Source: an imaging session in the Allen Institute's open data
# Somatostatin cells in visual cortex change their favourite picture when the eye moves

A mouse runs on a disc while one photograph, familiar from weeks of training, flashes again and again. A somatostatin interneuron in its primary visual cortex ignores five flashes in a row. Then the eye jumps several degrees, and the cell answers every flash that follows. Nothing on the screen has changed.

Somatostatin (Sst) cells are often described as broad averagers, which sum the activity of a wide patch of cortex and return it as inhibition. Most of the cells in this session did respond to nearly every picture. Yet where the eye pointed mattered about as much as which picture was shown. The cells also disagreed about repetition: on the first flash of a new picture, some responded half as much again and others dropped to little more than half, so that their average barely moved.

## The circuit and the experiment

From other work, Sst cells are excited mainly by nearby pyramidal cells, through synapses that strengthen with repeated use. Many inhibit pyramidal dendrites, and they are themselves inhibited by VIP interneurons. They tend to prefer large stimuli, and they become more active as a stimulus grows familiar over days (Hayden and colleagues, 2021).

Here 22 cells carrying the calcium indicator GCaMP6f were imaged 31 times a second, 275 µm deep in primary visual cortex, near the bottom of layer 2/3. The mouse, a six-month-old male, had seen the same eight photographs in 27 earlier sessions while learning to lick when one replaced another. This was its first passive session, with no spout and no reward.

For an hour, pictures appeared for 250 ms, separated by 500 ms of grey. Each repeated about 12 times before changing. There were 4,620 flashes, 354 changes and 184 flashes left out. Five minutes of grey came before and after, and a 30-second film played ten times at the end.

Twenty cells were broadly responsive, and figures quoted below are their medians unless stated. The other two come last. A response means the rise in fluorescence from flash onset to about 250 ms later.

## Eye position reorders the cells' preferences

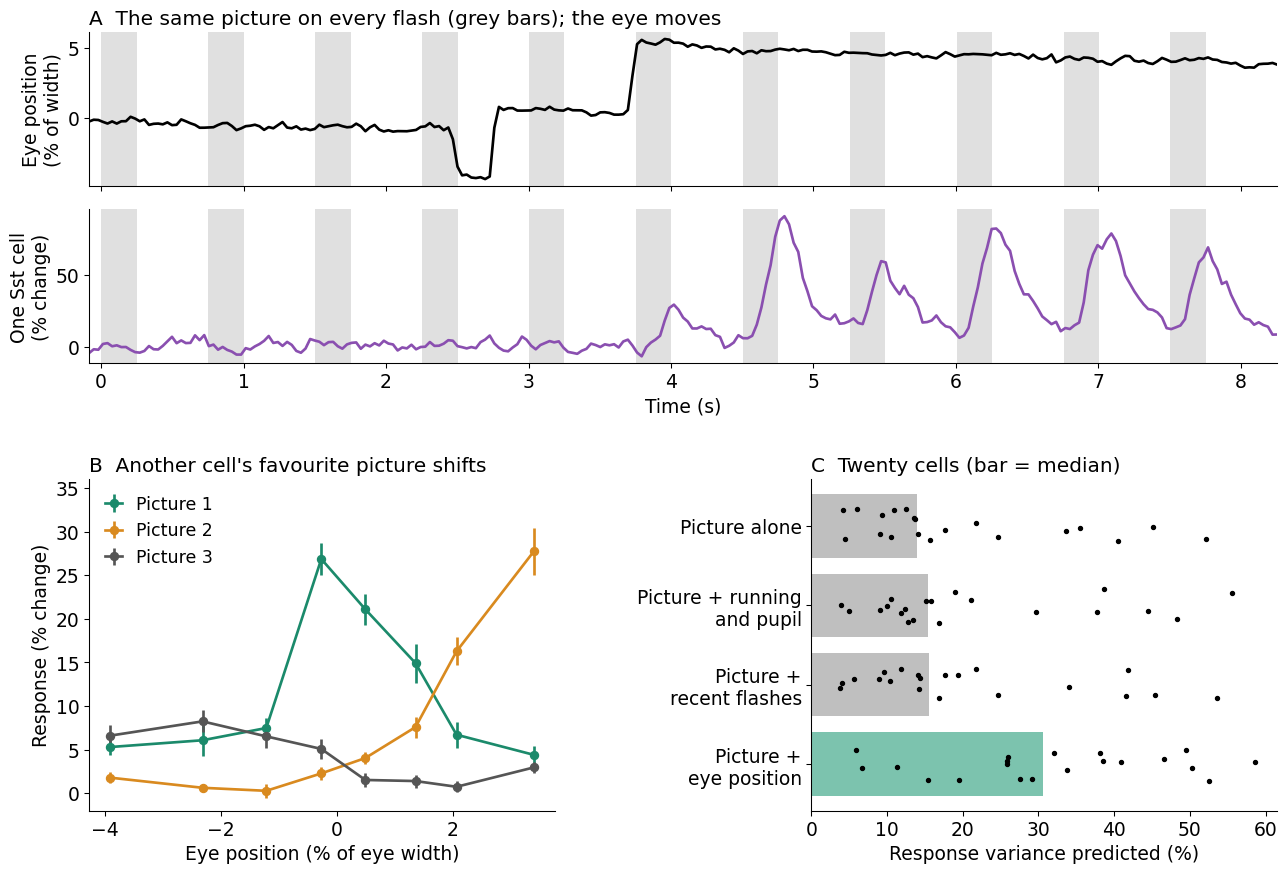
The eye made about 12 saccades, or quick jumps, per minute. For 90% of flashes its horizontal position stayed within a band just 8% of the eye's width, roughly 9 to 15 degrees on an assumed eye geometry.

That was enough to change what the cells preferred. Panel A shows the striking case described above. The cell in panel B brightened by 27% to one picture when the eye was central, but by only 4% when the eye was to one side. Its response to a second picture went the other way, from 2% to 28%.

Across the population, picture identity predicted 14% of the flash-to-flash variance in a cell's response, judged on held-out flashes. Picture and eye position together predicted 31% (panel C). Adding running and pupil size instead, or the recent history of flashes, reached only 15 to 16%. Eye position was not a simple volume control, since an effect common to all pictures reached only 17%.

A cell's profile across the eight pictures was reproducible when the eye stayed on one side (correlation 0.89), and much less so between the two sides (0.48). The best picture differed between sides in 13 of the 20 cells, clearly so in eight. Single flashes in the 20 cells identified the picture 75 to 83% of the time when the eye stayed on one side, where chance is 12.5%. The same readout fell to 40 to 50% when the eye was on the other side.

Eye position did covary with running and with small movements of the brain, but these do not explain the result. With running, pupil size, brain motion, flash history and slow drift already accounted for, eye position still raised the prediction from about 22% to 39%. Its effect was present both during running and at rest.

The probable mechanism is simply that the picture slides across each cell's receptive field. A cell that evenly summed a wide area should change little with so small a slide, so these cells may weight particular inputs heavily, or have a steep threshold that magnifies small differences. Receptive fields were not mapped, so neither idea was tested.

## Some cells fade with repetition and others build

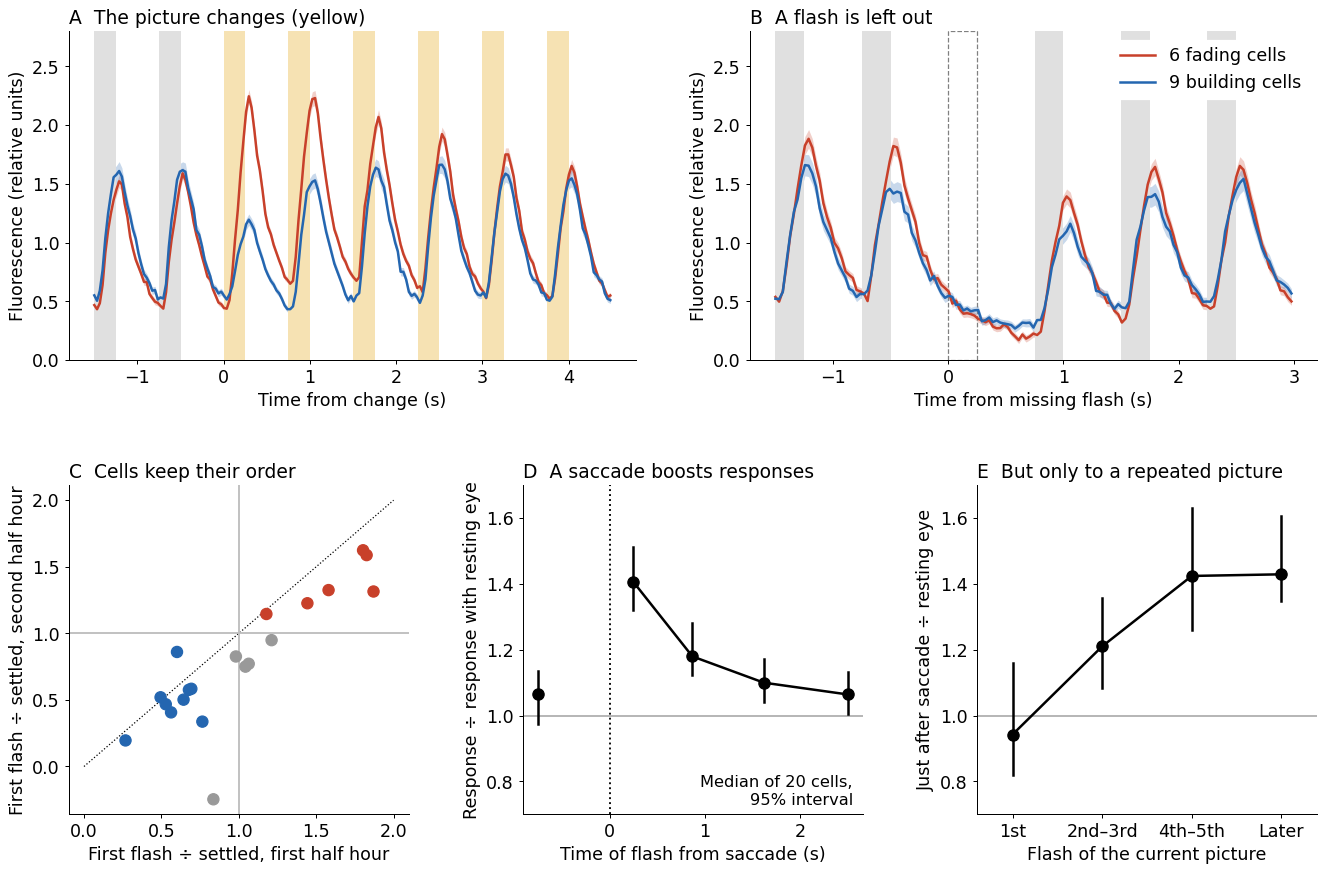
Averaged over the 20 cells, the first flash of a new picture evoked 0.94 times the settled response, meaning the response to that picture from its sixth flash onward. This near equality hid two opposite behaviours (panel A).

Six fading cells responded 1.50 times as strongly to the first flash. They stayed high for the second, then declined over about four more. Nine building cells gave only 0.57 times their settled response to the first flash and reached full strength by the second. Five cells lay between, so these may be the ends of a continuum. Because one group had caught up before the other had faded, the population was most active on the second flash, 24% above its settled level.

The ordering of cells agreed between the two half hours (rank correlation 0.85, panel C) and between running and rest (0.91). The overall balance did shift: the average first-flash response was 1.1 times the settled one at rest but 0.8 during running, which became commoner as the hour went on. Both groups kept their direction for all eight pictures. Fading cells were also less tied to gaze: eye position supplied 16% of what picture and eye together could predict in them, against 51% in building cells.

Leftover calcium can make an indicator exaggerate the next response, which would mimic building. That may contribute, but building cells still reached only 0.75 when the previous picture had driven them about equally well. The size of the deficit also depends on how much background glow is removed. With a lighter correction it was 0.67, and it largely disappeared in the faintest cells. The background, presumably Sst axons and dendrites, behaved like the fading cells, starting at 1.3 times its settled response.

No cell responded to a missing flash (panel B), as is usual for Sst cells in this task, where omissions excite VIP cells (Najafi and colleagues, 2025). The longer pause did not refresh the cells either. The next flash evoked 0.73 of the expected response in building cells and 1.01 in fading cells, or 0.67 and 0.86 allowing for leftover fluorescence.

Depressing and sensitizing Sst cells are known from ten-second presentations of a high-contrast stimulus (Heintz and colleagues, 2022). Here a similar division appears with familiar photographs and survives half-second gaps. A reasonable guess is that fading cells inherit the adaptation of their pyramidal inputs, while building cells are dominated by facilitating synapses, which a new picture finds unprimed. Brief VIP inhibition after changes and omissions could produce the same weakness. The groups need not be molecular subtypes: Bugeon and colleagues (2022) found no detectable differences between Sst types in the visual responses they tested.

## A saccade refreshes the response to a repeated picture

A saccade puts a different patch of the picture on each receptive field, so it might be expected to act like a picture change, lifting the fading cells and lowering the building cells. Instead it lifted both.

When a saccade fell in the grey gap before a flash, all 20 cells responded more strongly than expected for that picture, eye position, running speed and pupil size (panel D above). Across 484 such flashes, responses were 1.41 times those with an eye that had rested for over three seconds. Saccade times shifted at random never gave more than 1.11. Building cells gained about 1.5-fold and fading cells 1.3-fold. The boost followed saccades in both directions and was largely gone after two seconds. The 33 saccades made during the long grey periods evoked no detectable population response.

Saccades often came with a brief check in running, and the pupil widened by about 2%. Yet checks without a saccade gave no boost (0.99), while saccades still gave one in steady running (1.3) and in a motionless mouse (1.6).

The boost depended on the picture having been repeated (panel E). It was 1.43 from the fourth flash onward and 1.21 on the second and third. On the 35 occasions when a saccade preceded the first flash of a new picture, it was absent (0.94, with a 95% interval of 0.82 to 1.16), in building and fading cells alike.

That pattern favours a visual explanation. Repetition probably tires the inputs that a picture drives, and a saccade moves the picture onto fresher ones, whereas a new picture has little adaptation to escape. Building cells might gain because a slightly shifted picture also keeps some of their synapses primed. Visual cortex does receive a non-visual saccade signal from the pulvinar nucleus of the thalamus (Miura and Scanziani, 2022), but a general boost from that source, or from arousal, should have lifted first flashes too.

## Responses grow with arousal, but running on grey evokes almost nothing

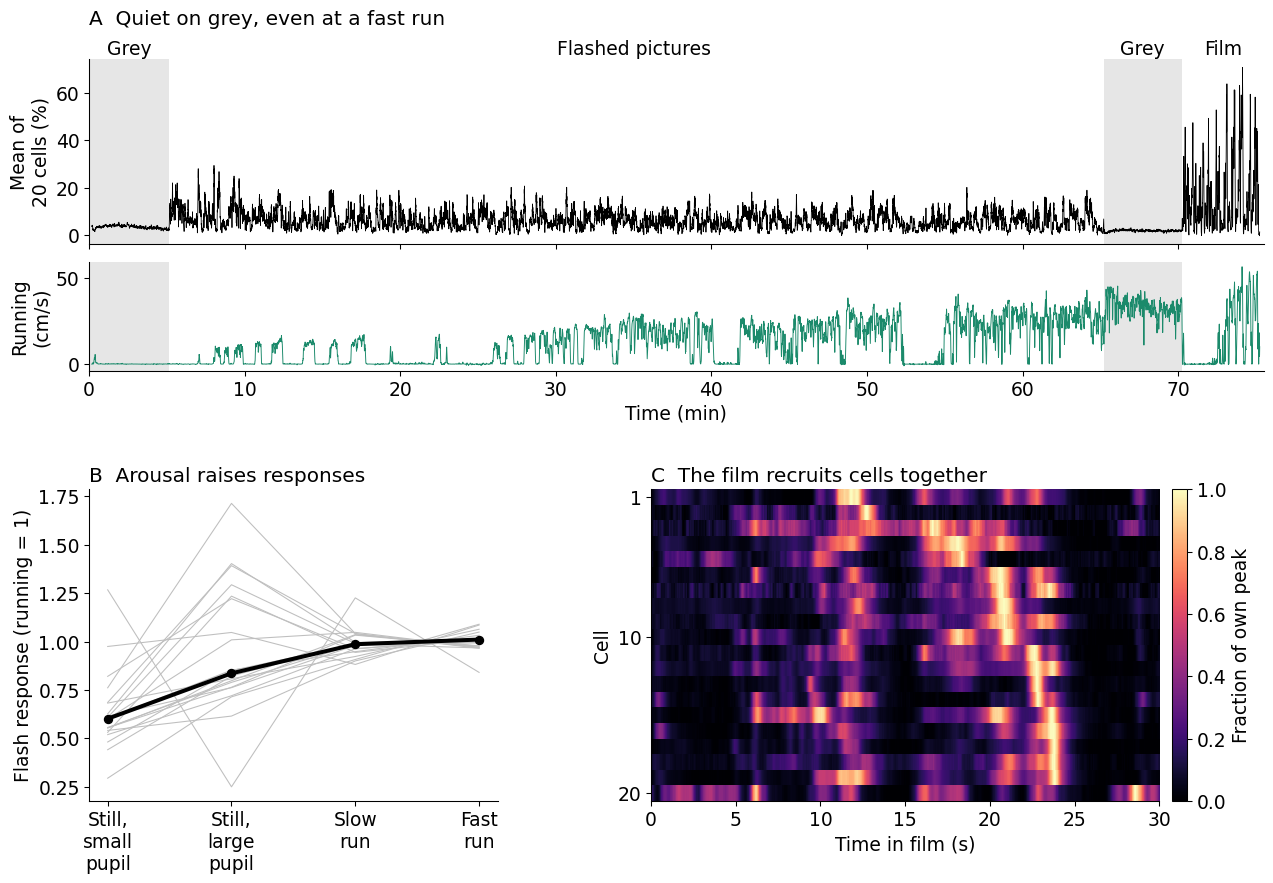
During the second grey period the mouse ran almost without stopping, at 33 cm/s on average, with a wide pupil. The 20 cells together produced three detectable calcium events in those five minutes (panel A). That is 0.03 per cell per minute, against 5.9 during the flashes and 26 during the film. Events were also rare in the first grey period (0.2), when the mouse sat still. Steady firing could have escaped detection.

With pictures on the screen, state did matter (panel B). Over the last 45 minutes of flashes, once the focus had settled, responses in a still mouse with a small pupil were 0.60 of those during running, and 19 of 20 cells were weaker. With a large pupil but no running they reached 0.84. Slow and fast running were indistinguishable, at 0.99 and 1.01. The mouse narrowed its eyelids during its late rests, which may explain part of the small-pupil deficit: the ratio was 0.69 with the lids wide open, and 0.76 over the whole hour.

The simplest disinhibition model has running excite VIP cells and so suppress Sst cells. These responses went the other way, in agreement with findings for large stimuli (Dipoppa and colleagues, 2018). That study also found that running raised Sst activity on a grey screen. There was no sign of that here, though the still and running grey periods lay an hour apart. Arousal probably amplifies the pyramidal drive to these cells, or their sensitivity to it.

The pictures also changed the mouse's state, although nothing was at stake. One photograph halved its average speed, to 6.6 cm/s against 12.5 for the others. When that picture arrived during a run, speed fell from 20 to 10 cm/s within about two seconds. The reason is unknown. The cells' picture preferences were similar during running and rest (correlation 0.83).

## A film drives most cells harder than their best picture

The peak of a cell's average fluorescence during the film was 4.4 times that for its best picture, and 18 of 20 cells favoured the film. The advantage was still 3.5-fold on repeats when the mouse sat still, and 2.9-fold against the best picture at the best eye position. Occasional flashes came much closer: a cell's largest signal among the pictures was about half to three-quarters of its largest in the film.

The film also recruited the cells together (panel C above). Single repeats resembled one another with a correlation of 0.63. One shared time course carried 49% of the variance in the cells' average responses, and 14 of the 20 peaked within the same 3.5 seconds. For a third of the film the population sat below a tenth of its cells' peak levels. During this film, Sst inhibition thus probably arrives in a few large, repeatable waves.

Sustained, moving input should suit facilitating synapses better than a quarter-second flash does. Calcium also accumulates during prolonged firing, however, and the film's advantage was only 2.5-fold for the steepest quarter-second rise. The film differs from the pictures in content and familiarity too.

## Timing follows the picture, and similarity falls slowly with distance

Flash responses reached a fifth of their height at about 100 ms, half at 139 ms, and peaked at 283 ms, just after the picture vanished. Half-rise times ranged from 118 to 170 ms across cells. This order was repeatable for the same pictures (rank correlation 0.77) but carried over poorly to different ones (0.38), so there was little sign of a fixed sequence. The picture itself moved the typical half-rise between 118 and 162 ms. On the first flash of a new picture, half-rise came about 19 ms later, with 17 of 20 cells delayed. Building cells started late, as would fit synapses that need priming. Fading cells started on time and took longer only to reach half of a higher peak.

Cells less than 100 µm apart had more similar film responses than cells more than 200 µm apart (correlation 0.49 against 0.31). They also shared more of the flash-to-flash fluctuation left unexplained by picture, eye and state (0.16 against 0.10). Both trends exceeded those from shuffled cell positions. Picture preference showed only a marginal trend, and fading and building cells were intermingled. Neighbours probably draw on overlapping pyramidal cells that view nearby parts of the screen, while the response to repetition may be set cell by cell.

## Two cells are specialists

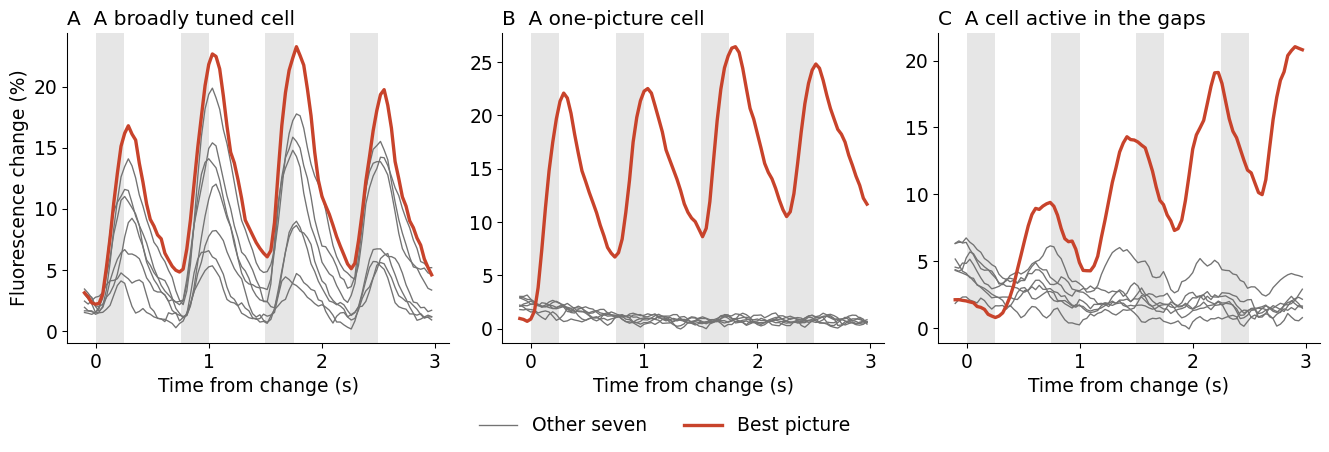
Of the 20 broad cells, 19 responded to at least five pictures and 11 to all eight (panel A). Their sparseness was 0.33, on a scale where 0 means equal responses to every picture and 1 means a response to only one. Broad did not mean constant. A typical cell rose clearly above its grey-screen noise on 27% of flashes, and its strongest tenth of flashes supplied 47% of its summed response.

The remaining two cells were quite different. One responded to a single photograph, with a sparseness of 0.98 (panel B). It was active in all 44 runs of that picture and in none of the 311 other runs. The second responded mainly to the disappearance of another photograph (panel C). Its signal began rising about 100 ms after the picture went off, peaked at 370 ms and grew over successive flashes. It was clearly active in 26 of that picture's 45 runs. When the flash was omitted, it did not respond at the expected time, so it was following the picture's offset and not the rhythm.

Neither cell followed the film (repeat correlations near zero), which drove all 20 others reliably. They may be Sst cells with unusually narrow inputs, or other neurons. A few percent of the cells labelled in this mouse line are fast-spiking parvalbumin cells (Hu and colleagues, 2013), although those are usually broadly tuned. Both specialists were faint, and their identity cannot be settled here.

## What this patch of cortex suggests

In this one mouse, Sst cells gave few detectable events without a patterned stimulus, and their responses grew with arousal. The mix of active cells depended on where the eye pointed, on whether the picture had just changed, and on whether the eye had just moved.

Neither pyramidal nor VIP cells were recorded, so the consequences are conjecture. If fading and building cells have different targets, a picture change would move inhibition from one set of dendrites to another, then briefly raise the total. A saccade across an unchanged picture would raise inhibition throughout the patch. If that boost comes from the image moving onto fresh inputs, shifting the picture by the size of a saccade while the eye rests should reproduce it.

